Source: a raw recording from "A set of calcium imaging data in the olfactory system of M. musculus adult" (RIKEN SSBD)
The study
In vivo two-photon GCaMP imaging of sensory neurons, their axon terminals in glomeruli, and mitral/tufted (M/T) cells in adult mice, to compare activity during nasal airflow and during odors at several dilutions.

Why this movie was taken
It is one trial of a concentration series that also has blank and benzaldehyde-mixture trials. The mouse is tracheotomized, with artificial sniffing, one cycle per 0.6 s (inferred). GCaMP3 reports calcium in M/T cells (dendrites in glomeruli, inferred). Odor: mixture containing valeraldehyde, 1:300 (inferred from the file label; proportions unknown). Both panels show the same 509 x 24 µm strip, 0.66 µm per pixel, enlarged 3x. Top: fluorescence in gray, fixed contrast, lightly smoothed. Bottom: dF/F against the mean of 48-53 s, 4 µm blur: black no change, red +30%, yellow +80%, white +150% or more, blue -25%, cyan -50%. 207 frames, 0.106 s apart, each the mean of 3 scans, cover 48.0-69.8 s of a 73 s recording. Stimulus and sniff times are not recorded; odor onset near 55 s is only inferred from sampled trials of the series. No motion or bleaching correction; detector offset not subtracted.

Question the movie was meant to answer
Does M/T-cell calcium change around odor presentation, and if so when, where along the strip, and with what relation to the sniff cycle?

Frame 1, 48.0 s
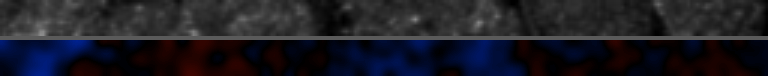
The strip crosses the surface of a living mouse's olfactory bulb, where mitral and tufted (M/T) cells probably spread their dendritic tufts inside glomeruli. Each glomerulus collects axons from sensory neurons sharing one odorant receptor. Those axons release glutamate onto the tufts, while periglomerular and other interneurons shape or suppress the output. Calcium enters active M/T dendrites through voltage-gated channels and NMDA receptors, and GCaMP3 reports it with a lag of a few hundred milliseconds, so 0.6 s sniffs may only partly resolve. Sensory neurons in mice are also known to respond to airflow pressure, so artificial sniffing alone could drive a rhythm here. The experiment asks what a valeraldehyde-containing mixture adds to, or takes from, that activity.

The M/T cells are now in their pre-odor state. GCaMP3 is dim in several stretches of fine-textured neuropil with scattered brighter puncta, divided by dark gaps that may be vessels or borders between glomeruli. Calcium sits modestly below its baseline mean at one end and in the middle of the strip, and slightly above it in between. This patchiness could reflect different sniff phases in different glomeruli, spontaneous firing or noise, and a single frame cannot separate them.

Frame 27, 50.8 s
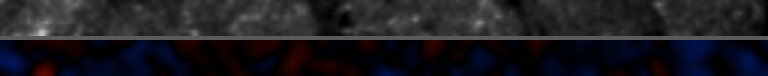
Before any expected odor, the M/T dendrites take in calcium in small, regular pulses paced at the artificial sniff. The end territory is highest near 48.2, 48.8, 49.4, 50.0 and 50.6 s and lowest between, so its highs come every 0.6 s, with swings of about 8% on either side of its mean. Its neighbour pulses nearly as strongly, the middle territory by about 3-4%, and those at the opposite end by only 1-3%.

A beat this regular, graded by territory, argues against spontaneous bursts and pixel noise. It favours airflow-driven glutamate release from sensory axons, to which the tufts of one glomerulus respond together. Sensory neurons are known to sense nasal pressure (PMC8007577), and the no-odor trial carries the same 0.6 s rhythm throughout. The tissue barely moves with the beat, which makes sideways motion an unlikely source, although focus in depth is not tested. Without an airflow record the link is strong rather than proven.

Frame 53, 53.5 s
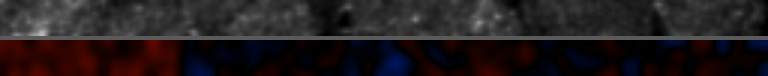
The M/T dendrites keep pulsing once per 0.6 s cycle, and each territory holds its own phase. The end territory peaks near 51.2, 51.8, 52.4, 53.0 and 53.5 s and drops roughly 10% below its mean in between; the highs do not recur only every 2 s. At 53.5 s the raised zone includes its neighbour and stops sharply at a line of puncta, probably a glomerular border. Within a cycle, calcium entry during the airflow-driven burst is followed by extrusion before the next one.

The glomeruli are not synchronous. The neighbour peaks about 0.07 s before the end territory, while the middle territory peaks almost together with the end territory. Dendrites just past the border swing by only 2-3%, and a dim territory further along by about 1%, peaking earliest. The no-odor trial shows the same order. Differences in when air pressure reaches each set of sensory neurons, or in how strongly they sense it, would fit. This is the background rhythm that an odor must add to, retime or erase.

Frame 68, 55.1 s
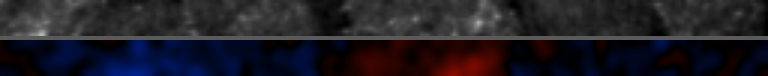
The M/T dendrites keep their 0.6 s beat until about 54.8 s, when a middle territory breaks step, making it the candidate start of an odor response. It stays within its ordinary swings through 55.0 s and then lies about 5% above its mean at 55.1 s, more beside the bright puncta. That is small, but it comes when this territory's cycle should be at its low, so calcium is about 10% above what airflow alone predicts, as expected if sensory axons there received an extra drive. The no-odor trial shows no such departure, though a single frame still needs persistence to confirm it.

The end territory keeps time, peaking near 54.15 and 54.8 s with lows at 54.6 and 55.0 s. Its fall by 55.0 s is no faster than in earlier cycles, so it needs no focal shift. The neighbours' low at 55.1 s is their expected trough and need not mean lateral inhibition.

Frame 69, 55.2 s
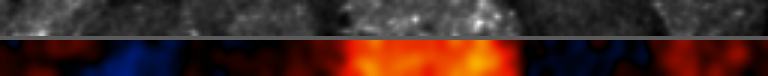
The M/T dendrites of the middle territory are now taking in calcium fast, the clearest sign yet of an odor response. GCaMP3 there climbs within about 0.1 s from near baseline to about 45% above it, and to 55% or more in places, well beyond any airflow swing. Such a rapid, shared rise suggests synchronous glutamate release from sensory axons onto these tufts, probably amplified by excitation among the dendrites.

The response stops sharply at both edges, while the dim territory next door stays near or slightly below baseline. That argues against focal shift and fits glomerular input. Two hotspots in about 115 µm could mean one large glomerulus or two adjoining ones.

Dendrites at the end that had been quiet also rise, to about 13%. Their pre-odor pulses never exceeded about 6%, so a second glomerulus is probably joining within 0.1 s of the first. Dendrites beyond the line of puncta remain at their trough when their next airflow pulse should be starting, a possible first sign that odor reduces activity there.

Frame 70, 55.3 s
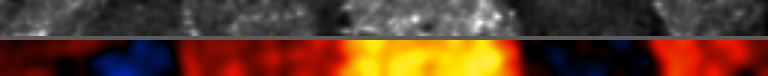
The odor response is spreading to more glomeruli while the middle one keeps strengthening. M/T dendrites there have gone from about 45% to roughly 75% above baseline in 0.1 s, so calcium entry still outpaces extrusion, although GCaMP3's slow binding makes the true calcium rise earlier than its signal. The two hotspots are blending into a nearly even response, consistent with tufts sharing input, but this does not settle whether they belong to one glomerulus or two.

Dendrites at the previously quiet end reach about 27%, confirming their response. The territory between the middle one and the line of puncta rises from near baseline to about 18%. Airflow moved it by only 2-3% before, so it too is probably being recruited, one frame after the quiet end.

The dim territory between the two first responders stays near baseline. Dendrites beyond the puncta miss the airflow pulse due now and remain at their trough, so odor seems to remove an input there rather than add one. This mix favours receptor-specific input over spreading excitation or a field-wide focal shift; active inhibition remains unproven.

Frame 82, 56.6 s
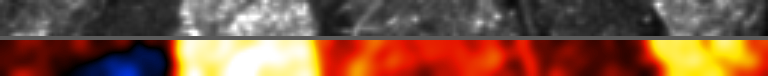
The glomeruli now answer the odor with different time courses. M/T dendrites between the puncta line and the middle territory take over as the strongest responders: GCaMP3 climbs from about 18% to 100% by 55.7 s and to about 135% by 55.95 s, past 150% in places. It dips near 56.15 s and refills to about 145% by 56.5 s, so each 0.6 s sniff tops up their calcium. The formerly quiet end climbs to about 70% by 55.95 s and 85% by 56.6 s.

The middle glomerulus peaks near 115% at 55.6-55.7 s and sinks to about 33% while the others remain high, so odor withdrawal is an unlikely cause. Receptor adaptation, presynaptic inhibition of sensory axons or periglomerular inhibition could each explain it.

The dim territory is being recruited too, from near baseline at 55.8 s to about 12%. Dendrites beyond the puncta lose their airflow pulses altogether and stay flat, about 11% low in the most affected strip, close to the bottom of their former swings. The first end territory keeps pulsing but peaks about 0.25 s later in the cycle, on a raised mean: odor has retimed it. Lost sensory drive or inhibition could silence the pulses; the no-odor trial keeps them.

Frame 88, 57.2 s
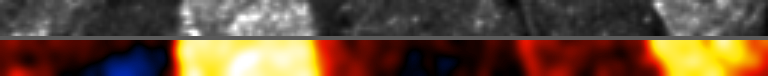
The odor response is now splitting into transient and sustained glomeruli. M/T dendrites of the middle glomerulus lose their remaining calcium signal, declining steadily from about 33% to 5%, with small patches at or below baseline at 57.2 s. No new rise interrupts the fall, so recent sniffs apparently add little calcium there. The strongest responder still refills, so odor drive continues elsewhere. This strengthens a glomerulus-specific cause, such as receptor adaptation or local inhibition, without choosing between them.

That strongest responder sags to about 100% at 56.8 s and regains nearly 140% by 57.0-57.1 s, one 0.6 s cycle after its previous swing. The first end territory does nearly the opposite, peaking near 30% at 56.8 s and falling by 57.1 s. One shared period with different phases argues against focal movement and fits sniff-paced input with glomerulus-specific timing. The formerly quiet end holds near 80-85% with little rhythm. The dim territory now pulses too, reaching about 15% in step with the strongest responder.

Dendrites beyond the puncta stay flat, about 11% low in the most affected strip, with their airflow pulses still missing, as lost sensory input or tonic inhibition would produce.

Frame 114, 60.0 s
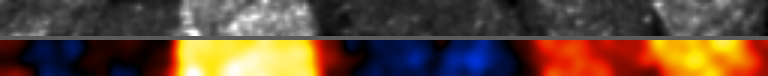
The odor-evoked pattern is still being reshaped, as one glomerulus ramps up over many sniffs while another goes silent. M/T dendrites in the dim territory pulse once per sniff, and the peaks grow from about 16-20% at 57.5 s to over 30% by 59.5-60.0 s, in step with the strongest responder. Slowly accumulating odor drive through lower-affinity receptors would fit; relief from inhibition is possible.

The middle glomerulus sinks to about 8% below baseline, up to 14% in places, and its sniff pulses vanish. It has lost even its airflow-driven input or is held down by inhibition. In awake and anesthetized mice, suppressed M/T calcium usually accompanies reduced glutamate input (PMC8059884), which favours silent sensory axons.

Field-wide bleaching is unlikely, because dendrites beyond the puncta regain weak pulses from about 58.2 s and return to baseline, so their silencing is temporary. The first end territory keeps its later-phase pulses while its mean falls to baseline.

The strongest responder beats between about 120-130% and 75-95%, so odor drive clearly persists. The formerly quiet end eases from about 80% to 67%. The 0.6 s pacing is plain across these glomeruli, except where input has been lost or saturates.

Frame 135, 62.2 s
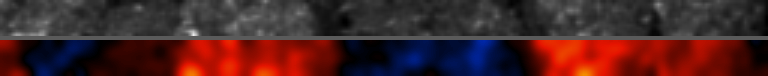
The odor response is probably switching off, because the two sustained glomeruli now lose calcium together. M/T dendrites of the strongest responder refill with each sniff up to a last peak near 104% at 61.25 s, then fall to about 45% at 61.7-61.9 s, where only a brief shoulder marks the next sniff, and 25% by 62.2 s. The formerly quiet end holds near 62% through 61.25 s and drops to about 16%. Odor leaving the nose would end glutamate release in both, leaving extrusion and GCaMP3 unbinding to set the decay; the other odor trials turn down at about the same moment.

Dendrites beyond the puncta do the reverse. Their pulses jump from about 8% to 18% at 61.3 s and to 27% at 61.9 s, above their pre-odor size, so these tufts are released from suppression just as odor drive fails elsewhere.

The late-recruited glomerulus peaks near 36-38% in step with the strongest responder until 60.7 s, sinks to about 14% at 61.6 s, then rises to 29% at 62.2 s against the general fall: an off-response, or a pulse moved to a new phase.

The middle glomerulus stays flat, about 8% low, so its suppression outlasts its neighbours' strong activity so far.

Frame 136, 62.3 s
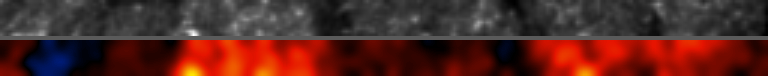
The M/T dendrites of the suppressed middle glomerulus begin to take in calcium again, as the strongest responder also stops declining. Within 0.1 s the middle glomerulus rises from about 6% below baseline to 7% above it. It had lain flat within about 1% for some 3 s, so this step is too large to be ordinary fluctuation, although one frame cannot show that it will last. The strongest responder rises from 25% to about 34%, the formerly quiet end gains only a few percent, to about 19%, and dendrites beyond the puncta have barely left their trough. The late recruit is already slipping from its high at 62.2 s.

A new breath of air driving sensory axons, with or without residual odor, would explain the shared rise. The late recruit peaks ahead of it, so it now occupies a different part of the sniff cycle from the strongest responder, whose rhythm it followed earlier.

For the middle glomerulus, recovered sensory input or lifted inhibition are both possible. The first end territory still has a patch about 6% low and slightly falling, which argues against a uniform brightness shift.

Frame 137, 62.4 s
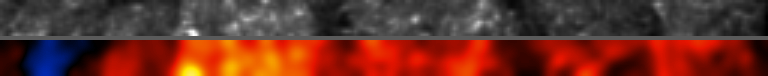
The middle glomerulus has escaped its suppression: its M/T dendrites go from about 7% to 26% above baseline in 0.1 s, and to 35% in places. The rise fills the territory between its dark gaps and exceeds its pre-odor swings, so this is renewed calcium entry rather than simple recovery, although a lasting change still needs more frames.

The strongest responder also refills, to about 49%, and dendrites beyond the puncta rise to about 18%. The late recruit, which rose first, is falling, and the formerly quiet end changes little. This staggered order fits one sniff reaching glomeruli at different phases, and the still-low patch at the first end argues against a field-wide brightness change.

The middle glomerulus responded early, then fell silent, and now fires again as its neighbours weaken. Its silence depends on dose: in the trial with the 1:8100 mixture it kept pulsing about 50-60% above baseline through the odor. A strong dose may therefore have silenced its sensory axons by adaptation or depolarization block, which is known in sensory neurons lacking the cAMP buffer OMP (PMC7198493). Dose-dependent inhibition of its dendrites, followed by release or rebound, also fits.

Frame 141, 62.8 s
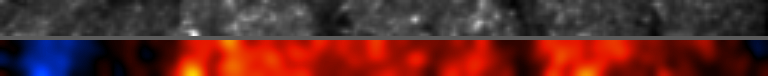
The M/T dendrites complete one shared pulse, and its staggered decay shows glomeruli running at different phases. GCaMP3 in the strongest responder peaks at 62.5 s, near 58%, then sinks to about 34% by 62.8 s. Dendrites beyond the puncta also peak at 62.5 s, at about 24%, and fall to near baseline within 0.3 s, so calcium entry there was brief and extrusion soon dominated.

The late recruit does the reverse, dipping to about 19% at 62.4-62.5 s and regaining about 31% by 62.7-62.8 s. Its highs at 62.2 and 62.8 s are one 0.6 s cycle apart, favouring sniff-paced input over a single off-response, now about half a cycle away from the strongest responder.

The formerly quiet end falls from about 20% to 9%, so its decline continues, consistent with odor leaving. The middle glomerulus peaks near 32% and eases only to about 20%, supporting a real escape from suppression. The first end territory loses its pulse and sinks, its low patch to about 15% below baseline, so airflow input there is lost or inhibited just as it returns elsewhere.

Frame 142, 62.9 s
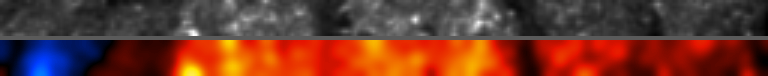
The M/T dendrites of the middle glomerulus take in a second pulse of calcium, confirming that its escape from suppression was more than one stray burst. GCaMP3 there jumps from about 22% to roughly 46% above baseline in 0.1 s, higher than at 62.4 s, so new entry is probably adding to calcium or bound indicator left from the first pulse.

The two rises begin about 0.6 s apart, one sniff cycle, and the order repeats: the late recruit peaks just before and is already easing to about 26% as the middle glomerulus climbs, the strongest responder refills to about 46%, and dendrites beyond the puncta start upward. The beat has run at 0.6 s since before the odor, so sniff-paced input is well supported even without a sniff record. The late recruit is about half a cycle out of step, so whether it leads or lags cannot be said.

The formerly quiet end rises by only about 7% and the first end territory's patch stays 15-20% low, arguing against a shared focal shift. Whether residual odor or air alone drives the pulse remains open.

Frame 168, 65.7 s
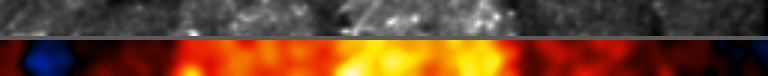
The middle glomerulus now mounts a delayed, sustained response that rivals its first one, built from sniff-paced pulses. GCaMP3 in its M/T dendrites peaks near 66% at 63.2 s, 93% at 63.7 s and 104% at 64.3 s, then at about 100% and 96%, with troughs of 40-75% between, every 0.6 s. A slender oblique process, probably a dendrite, again stands out as it fills with calcium, so each sniff replaces what extrusion removes.

The strongest responder beats between about 40% and 65%, and the formerly quiet end fades toward baseline. The pulses of the middle glomerulus come about 0.1 s earlier in the cycle than its airflow pulses did before odor, matching its timing during odor in the 1:8100 trial, so residual odor rather than air alone probably drives it. In that weak-dose trial it never fell silent during the odor. A high dose that blocked its sensory axons, or recruited inhibition, until it thinned would fit better than brief rebound.

At the first end, the low patch recovers from about 18% to 7% below baseline with hardly any pulse, although a process brightening at its edge leaves a small focal shift possible there.

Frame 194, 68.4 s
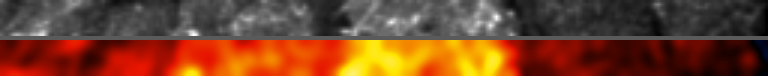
The middle glomerulus keeps its M/T dendrites loaded with calcium about 7 s after the probable odor offset, but the response is slowly running down. Its sniff-paced peaks fall from about 88% at 66.1 s to 77% at 67.3 s and 69% at 68.5 s, with troughs falling from 65% to 55%. The strongest early responder also beats near 30-50%, while the late recruit swings between about 10% and 25% half a cycle out of step and the formerly quiet end stays at about 10% or less. Indicator unbinding should have finished by now, so some glomeruli must still receive drive. Odor clearing slowly from the nasal mucus fits the gradual decline and the unbroken beat; sensory-neuron afterdischarge or recurrent excitation among tufts could add to it.

The first end territory leaves its suppression: its low patch reaches about 13% above baseline at 67.2 s and 17% at 68.4 s. Its pulses return too, every 0.6 s but far later in the cycle than before odor. Dendrites beyond the puncta pulse steadily between about 5% and 24% at their pre-odor phase, a larger beat on a higher mean than before odor.

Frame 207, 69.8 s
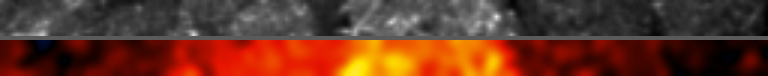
The glomeruli are still being driven about 8 s after the probable odor offset, and the drive keeps the sniff pace. GCaMP3 in the middle glomerulus swings between peaks of about 69%, 64% and 56% and troughs of about 53% and 44%, so each cycle brings new calcium entry into its M/T dendrites while the level slowly falls. Its pulses are drifting later in the cycle, part of the way back to their pre-odor timing, as expected if residual odor is giving way to plain airflow. Dendrites beyond the puncta share those troughs, falling to about 3% by 69.4 s, whereas the late recruit peaks then, at about 20%. One period with different phases argues against a shared focal shift. The beat has kept time for over 20 s, as an external sniff pump would.

The strongest early responder drifts down to about 30-35% with smaller refills, as slow odor clearance or fading sensory afterdischarge would produce. The quiet end is near baseline, and the first end territory pulses around 10% above it, so neither shows clear suppression. Over this trial, the odor both switched glomeruli on and off and changed when in the sniff cycle several of them were active.

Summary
Mitral and tufted (M/T) cells extend dendritic tufts into glomeruli, where sensory axons sharing one receptor excite them and interneurons restrain them; GCaMP3 reports the resulting calcium with some delay. Before odor (48.0-54.9 s), every territory pulsed once per 0.6 s, each at its own phase, as in the no-odor trial; airflow on sensory neurons is the likely drive. From 55.1 s the middle glomerulus responded first, reaching about 115% by 55.7 s, then fell to baseline by 57.3 s and about 8% below it, without pulses, until 62.2 s. Its neighbour reached about 135-145% by 56.0-56.5 s and kept pulsing, as the formerly quiet end held 60-85%. A dim territory ramped from 56 s to 38% at 60.6 s. Dendrites beyond the puncta lost their pulses from 55.2 s and regained them from 58 s, with larger ones from 61.3 s. The sustained glomeruli fell together after 61.3 s, probably because odor was leaving. The middle glomerulus then fired again from 62.3 s, reached about 104% at 64.3 s and still stood near 55% at 69.8 s. Receptor-specific input, adaptation and inhibition could together create this sequence, but the movie does not separate them.

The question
Largely answered. M/T calcium clearly changes around the inferred odor presentation, and the changes are specific to glomeruli. The onset is at 55.1-55.3 s; 60.0 s shows strong activity in the middle glomerulus's neighbour and the formerly quiet end while the middle one is suppressed; 62.3-64.3 s shows the middle one's return. The other three odor trials examined begin within about 0.2 s of the same time, and the no-odor trial shows at most a bump of roughly 10% at the quiet end, so odor is the likely cause. Activity follows a 0.6 s beat, steady to about 0.02 s over 20 s beyond the puncta, with glomerulus-specific phase. Sniff pacing is therefore well supported, though without sniff or valve records the phase of airflow and exact odor latency remain unknown.

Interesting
1. The middle glomerulus is excited, silenced, then excited again for over 7 s. At 1:8100 it kept pulsing at about 50-60% through the odor, so its silence depends on dose. High dose may block its sensory axons by depolarization, or recruit inhibition, until the odor thins. The sequence and, from one weak trial, the dose dependence are clear; the cause is uncertain. Repeat the dilutions, image the sensory axons, and block GABA receptors locally.

2. Odor retimes the sniff pulses of some glomeruli. The first end territory shifts about 0.25 s later, the late recruit joins the strongest responder during odor and is half a cycle away afterwards, and dendrites beyond the puncta keep their phase throughout. This could give the bulb a timing code. Confidence in the shifts is high, in their cause low. Record airflow, and change sniff rate or pause it.

3. Odor erases airflow pulses beyond the puncta and, after odor, in the first end territory until about 66 s. In other work, suppressed M/T calcium usually accompanies reduced glutamate input (PMC8059884), so lost sensory drive is the leading idea and lateral inhibition an alternative. The loss beyond the puncta recurs in all four odor trials examined and not in the blank. Image axons and M/T dendrites together while silencing interneurons.

